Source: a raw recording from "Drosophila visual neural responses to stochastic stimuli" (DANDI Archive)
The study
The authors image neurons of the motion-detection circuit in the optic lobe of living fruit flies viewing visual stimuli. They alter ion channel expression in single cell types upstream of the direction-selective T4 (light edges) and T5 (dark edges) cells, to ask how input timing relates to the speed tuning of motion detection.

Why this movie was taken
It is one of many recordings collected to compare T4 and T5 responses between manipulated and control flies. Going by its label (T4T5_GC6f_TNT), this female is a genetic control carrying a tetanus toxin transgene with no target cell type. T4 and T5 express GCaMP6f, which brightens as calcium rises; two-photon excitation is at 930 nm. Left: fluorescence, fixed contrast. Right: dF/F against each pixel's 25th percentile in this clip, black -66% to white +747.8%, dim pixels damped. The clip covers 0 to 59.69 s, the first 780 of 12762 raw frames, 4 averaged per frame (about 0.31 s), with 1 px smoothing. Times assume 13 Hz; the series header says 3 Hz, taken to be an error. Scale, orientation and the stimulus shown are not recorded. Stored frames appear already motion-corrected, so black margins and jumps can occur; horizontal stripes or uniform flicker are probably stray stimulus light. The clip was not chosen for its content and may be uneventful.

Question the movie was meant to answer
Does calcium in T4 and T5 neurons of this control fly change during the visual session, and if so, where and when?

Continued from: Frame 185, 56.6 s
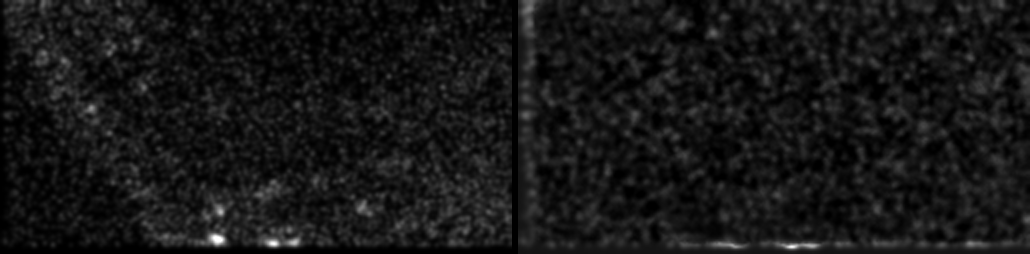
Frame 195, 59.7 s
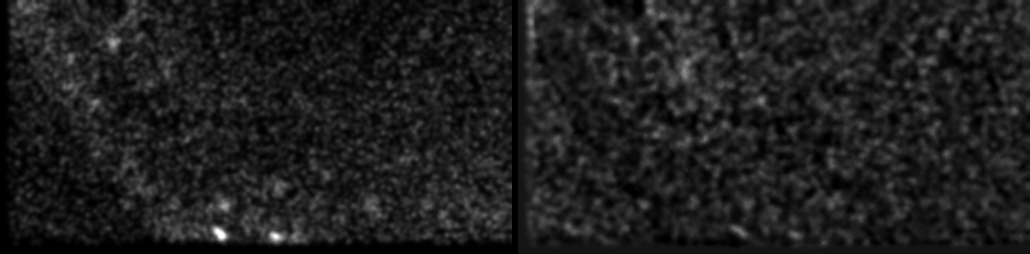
T4 and T5 arbors stay at baseline until 59.4 s, and a fifth response probably begins in the last frame. At 59.7 s a faint GCaMP6f patch appears in the inner tissue beside the original layer's upper stretch, while the far limb stays quiet. This resembles the start of the outward sweeps at 11.1 and 23.4 s. It is weak, but larger than any patch in the quiet stretches and close to the strength of the 23.4 s onset. The haze outside the tissue has been climbing since about 58 s, so another light edge may be entering view and driving T4. The outward light-edge sweep would thus recur about 48 to 49 s after the first. A single frame cannot show travel, however, and the tissue shifts slightly here, so refocusing is not excluded.

Overall, T4/T5 calcium very probably rose in four brief sweeps, starting near 11, 23, 34 and 46 s, through the layer, inner tissue and far limb. Two travelled outward and two inward. Within each direction the first came as the screen apparently brightened and the second as it darkened, as T4 responses to a light edge and T5 responses to a dark edge would.

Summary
T4 and T5 neurons compare time-shifted inputs about light and dark edges. From other work, motion in a cell's preferred direction depolarises it and opens calcium channels, and GCaMP6f then brightens; T4 responds to brightness increments and T5 to decrements (PMC5582866). In this toxin-control fly, upstream transmission should be intact.

Most arbors sat near baseline, interrupted by four brief sweeps. From 11.1 s, GCaMP6f brightened beside the curved layer, crossed the inner tissue (12.3 s) to its far end (12.9 to 13.2 s), and faded by about 15 s. In step, signal ran down the layer, along the bottom of its curve and into a thin far arm. A weaker sweep repeated this order in the inner tissue and the layer's near limb from 23.4 to about 26 s. The third (33.8 to about 36.3 s) ran in reverse, from the far end back to the layer's upper end. A weaker fourth crossed the inner tissue the same way (46.2 to about 48.6 s). The faint haze outside the tissue, probably stray screen light, rose during the first and third sweeps and fell during the second and fourth. Retinotopic columns driven by a light edge and then a dark edge, in each of two directions, would explain this. A faint patch at 59.7 s, as the haze climbs again, probably begins a fifth.

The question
Yes, with limits. Calcium in T4/T5 neurons very probably changes, in four episodes starting near 11, 23, 34 and 46 s, in the curved layer and the inner tissue out to its far end. Frames from 11.4 to 13.2 s show the strongest outward sweep, and 33.8 to 36.0 s show the reversed one; 23.4 s shows only a faint onset. Brain movement is an unlikely cause. The inner front travels steadily, at a similar pace in all four sweeps, signals fall by roughly half in 0.3 s as a fast indicator can, and comparable shifts in quiet periods produce no sweep. Other control flies show the same haze cycle and activity at similar moments, which points to a shared stimulus. The haze assigns the first and third sweeps tentatively to T4 and the second and fourth to T5. Without the stimulus record, the movie cannot prove edge contrast or direction, or measure speed tuning. Times also depend on the assumed 13 Hz.

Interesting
1. The sweeps reverse order, two outward and then two inward, while the haze alternates between rising and falling. This could be light and dark edges crossing one retinotopic map in opposite directions, recruiting differently tuned T4 and T5 cells. Confident of the order, moderately sure of the cause. Test: align the stimulus log, and co-express a calcium-insensitive red marker to expose movement.

2. The layer and the inner tissue are active together, but the layer's front covers roughly twice the distance in the same time. They may be different neuropils, each mapping the same visual field at a different scale. The neuropil identities are a guess. Test: identify the layers anatomically, map receptive fields in each, and repeat with T4-only and T5-only drivers.

3. The sweeps under falling light are weaker, clearly so in the layer; in the inner tissue the third and fourth are similar in strength. The layer may hold mainly T4 arbors, or T5 may respond less to this stimulus; adaptation or altered focus could also contribute. Low confidence. Test: randomise contrast and direction, vary the interval between stimuli, and average many trials with depth tracking. A contrast effect should survive; adaptation should lessen with longer intervals.

